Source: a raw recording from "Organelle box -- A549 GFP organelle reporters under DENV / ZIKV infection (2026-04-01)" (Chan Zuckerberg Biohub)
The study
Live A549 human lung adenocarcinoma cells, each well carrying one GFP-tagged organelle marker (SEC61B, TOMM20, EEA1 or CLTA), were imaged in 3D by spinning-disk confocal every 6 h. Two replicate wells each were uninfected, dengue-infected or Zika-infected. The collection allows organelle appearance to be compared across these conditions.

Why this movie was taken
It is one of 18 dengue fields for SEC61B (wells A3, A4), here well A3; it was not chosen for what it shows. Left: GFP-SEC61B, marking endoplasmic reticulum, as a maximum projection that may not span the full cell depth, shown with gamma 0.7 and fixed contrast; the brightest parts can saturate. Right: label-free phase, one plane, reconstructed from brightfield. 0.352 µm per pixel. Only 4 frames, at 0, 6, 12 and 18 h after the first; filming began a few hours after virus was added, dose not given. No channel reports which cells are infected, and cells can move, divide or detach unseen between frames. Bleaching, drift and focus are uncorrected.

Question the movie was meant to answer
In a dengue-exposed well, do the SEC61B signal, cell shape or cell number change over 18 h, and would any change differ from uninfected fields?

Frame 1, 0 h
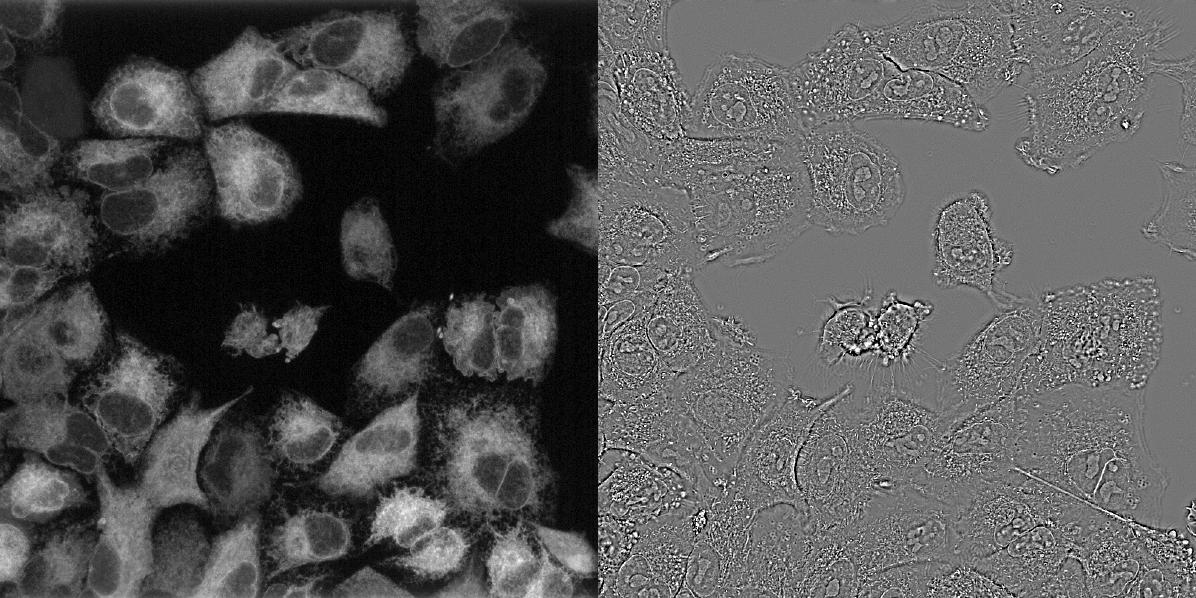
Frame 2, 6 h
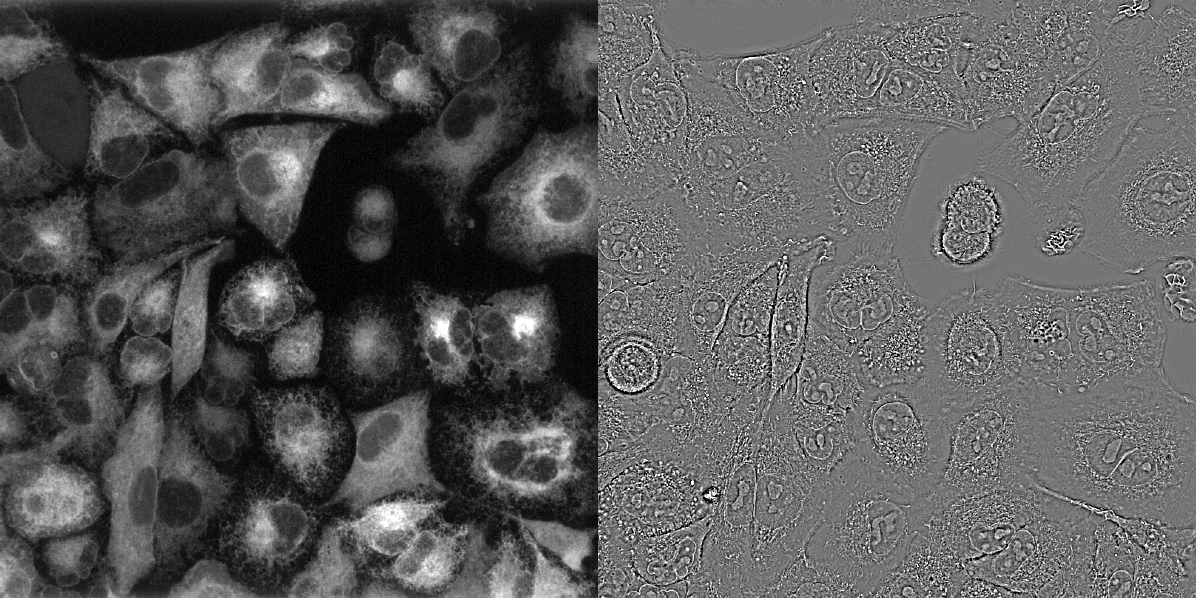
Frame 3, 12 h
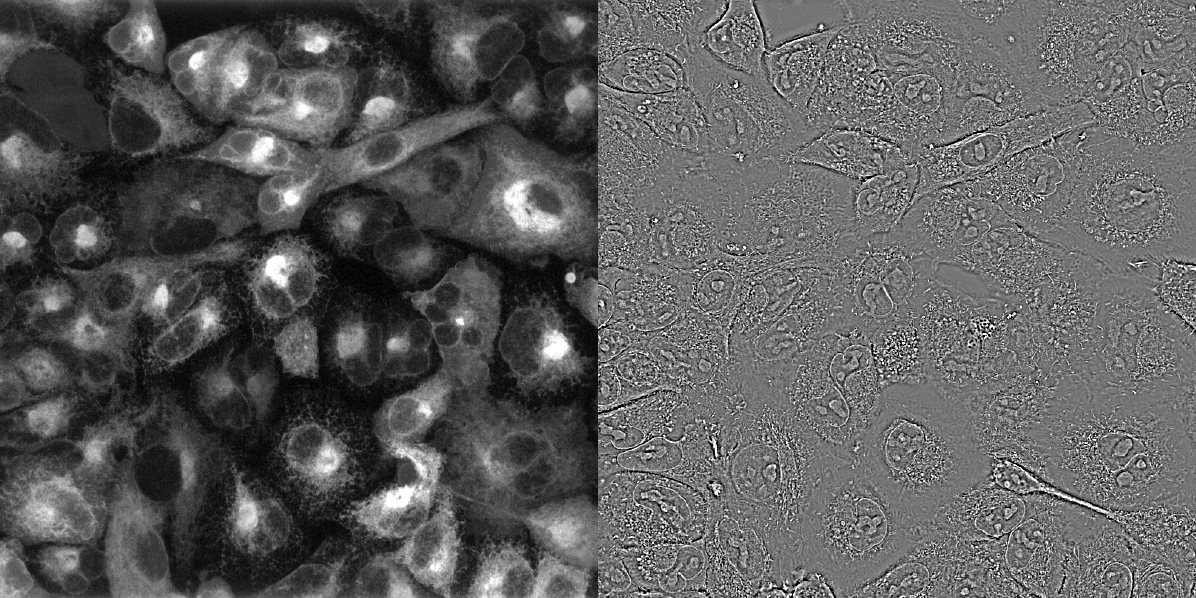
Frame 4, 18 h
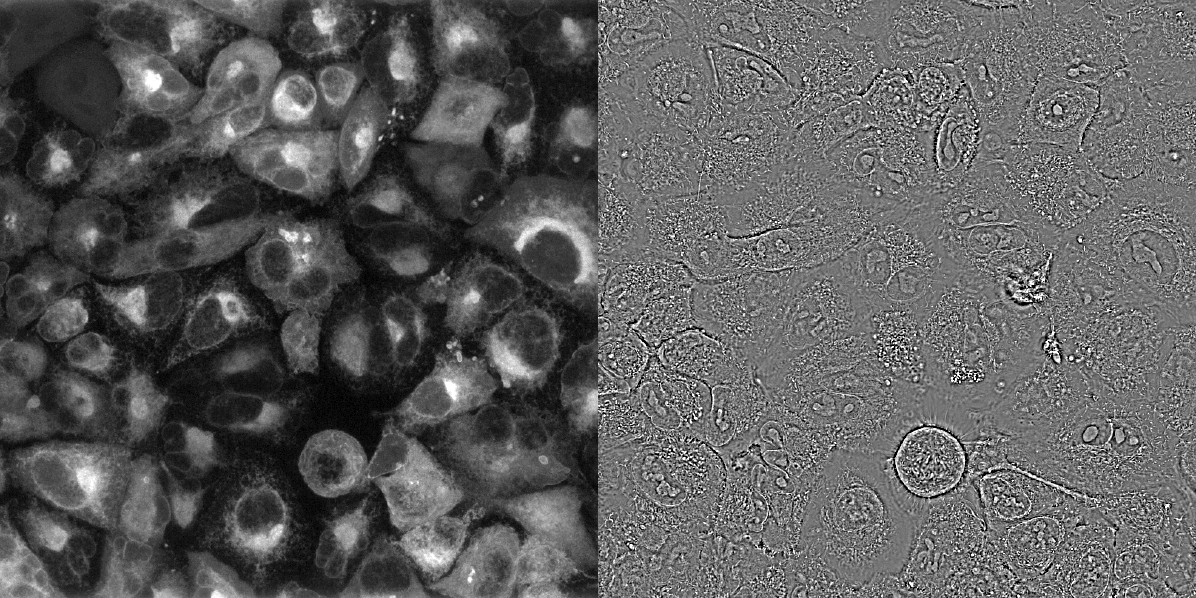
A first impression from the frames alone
Near-synchronous, sustained ER compaction across the field, mostly between 6 and 12 h. Seen: even reticular ER at 0 h; 11 compact SEC61B masses at 6 h, 28 at 12 h and 26 at 18 h by the earlier count, against at most three in uninfected fields. Mean signal stays nearly constant, which favours redistribution. Known: flaviviruses remodel ER near the nucleus. Inference: the spread through most of the layer within one or two intervals suggests either that many cells were infected at the start or that a shared response (stress, interferon, medium) also reaches uninfected neighbours. No channel reports infection, so these cannot be separated here.

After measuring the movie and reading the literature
Dengue wells gather ER beside most nuclei
In dengue-exposed lung cells the ER marker gathers, mostly within 12 hours, into a dense clump beside the nucleus at about 60% of the bright ER sites scored (30 of 48), against 0 of 32 in uninfected fields; published work already describes such clumps as the virus's replication compartment.

What the movies cannot say comes first: nothing marks infected cells, so the cause is inferred, and 6 h gaps without tracking cannot establish synchrony.

What they do show is clear. In the dengue-exposed well the endoplasmic reticulum is an even net at 0 h; by 12 h many cells carry a dense SEC61B mass beside or in the notch of the nucleus, with thin peripheral ER and nuclear rims still sharp. Maxima more than three-fold above their surroundings number 0/45, 10/50, 28/60 and 22/62; a second segmentation gives 0, 9, 32 and 25. The reader's counts are sound. In shuffled crops from 12 and 18 h, scored with condition hidden though I had seen the fields, masses were present at 30 of 48 dengue sites, 0 of 32 uninfected and 2 of 16 Zika.

The change repeats in the same dengue well (0, 3, 30, 30) and the second one (2, 9, 27, 23). Two uninfected wells stay at 3 or fewer with this score, though up to 5 with a wider ring and up to 7 at a 2.5-fold cut. At similar coverage an uninfected field has 2/56 and a dengue field 30/51. Saturation is at most 0.37% and texture is stable. Maximum projection may exaggerate contrast in thick cells, but the control wells were processed alike and flat cells also carry masses.

Several points narrow the claim. About 40% of main-movie maxima stay at or below 2.5-fold, so it is not the whole layer. Concentration eases from 12 to 18 h in all three dengue fields. Signal per cell area is flat in the main movie but rises 17% in DENV1_4, where the ring does not fall, so pure redistribution is not shown.

The best explanation, about 80% likely, is direct viral remodelling in cells infected early. It is ordinary. The nearest paper opened, PMC10754076, shows flaviviruses concentrating ER into perinuclear compartments with viral proteins, mainly for Zika and by its text for dengue; its rise from 16 h, in HeLa, is probably later than here. In dengue-infected U2OS, perinuclear ER rises with a reporter that starts at about 8 h and is half-maximal at about 14 h (PMC9640912). Sec61beta-GFP forms a dense central crescent in Zika-infected cells (PMC7708840), and a related virus concentrates ER in A549 (PMC11915877).

A shared signal reaching uninfected neighbours is neither excluded nor supported; neighbour correlations were inconsistent, high even in one uninfected field. No ER phenotype is in the record and no companion paper was found. What is left is an A549 count series; staining NS3 or dsRNA at 12 h would show which cells are infected.

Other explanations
R1. Shared response (interferon, ER stress, secreted viral protein) compacting ER in uninfected neighbours too: about 10% as main cause; untestable without an infection stain. For: most of the layer changes within about 12 h. Against: smooth cells sit beside mass-bearing ones and only 2 of 16 Zika sites are compact, though dose or virus could explain that. Neighbour correlation does not decide: main -0.07 and 0.04 at 12 and 18 h; DENV1_4 0.32 and 0.31; DENV2_0 0.44 and 0.34; uninfected1_6 0.67 at 12 h.
R2. Crowding, medium or plate position: about 5%. Similar-coverage comparison is against crowding (2/56 against 30/51 above 3x). Plate position is confounded with condition and cannot be separated.
R3. Reporter aggregation (OSER-like) provoked by infection: about 4% as a sole cause. Cells begin reticular, and uninfected wells with the same reporter lack masses; untagged cells are missing.
R4. Focus, saturation, display or maximum projection: about 1% as a sole cause. Projection of thicker cells may exaggerate contrast, but does not give compact masses in flat cells with sharp rims, and uninfected wells had the same processing.

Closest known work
PMC10754076 (opened, passages read), nearest. Live super-resolution imaging of Zika-infected HeLa cells: ER clusters grow, merge and converge into perinuclear main replication compartments holding NS proteins, rising sharply from 16 h and in over 80% of infected cells at 32 h; the text says dengue does the same (Figure S2B-E by its citation; not viewable). Same: perinuclear ER concentration in most infected cells over time. Differs: HeLa, another ER reporter, infection stained, mainly Zika.
PMC9640912 (opened, passages read): dengue-infected U2OS, 20 h live; perinuclear ER signal rises with the infection reporter, not in mock. Same virus and time window; different cells and reporter, and intensity rather than counted masses in the passages read.
PMC7708840 (opened, passages read): Sec61beta-GFP in Zika-infected U87; dense central ER crescent overlapping dsRNA. Same marker; fixed, 48 h, Zika.
PMC11915877 (opened, passages read): Japanese encephalitis virus concentrates perinuclear ER in several lines including A549, and its NS1 does so. Same cell line; other virus, fixed.
Left as new: only the A549, GFP-SEC61B, dengue 6-hourly counts, with no infection marker.

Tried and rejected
Lenient thresholds in a check (1.8x, 2.2x) also picked up ordinary perinuclear ER in uninfected fields (up to 35 and 12 objects), so the strict threshold, core-to-ring score and shuffled scoring carry the claim. With the widest ring, uninfected1_6 reaches 11 above 2.5x at 12 and 18 h and up to 5 above 3x, so 'at most three' in uninfected fields depends on the setting. Nearest-neighbour correlation was uninformative. Tracking was not attempted because 6 h gaps with division make identities unsafe. Bystander and companion-paper searches found nothing relevant. Fields of one well are not independent, so no significance test between conditions was made.

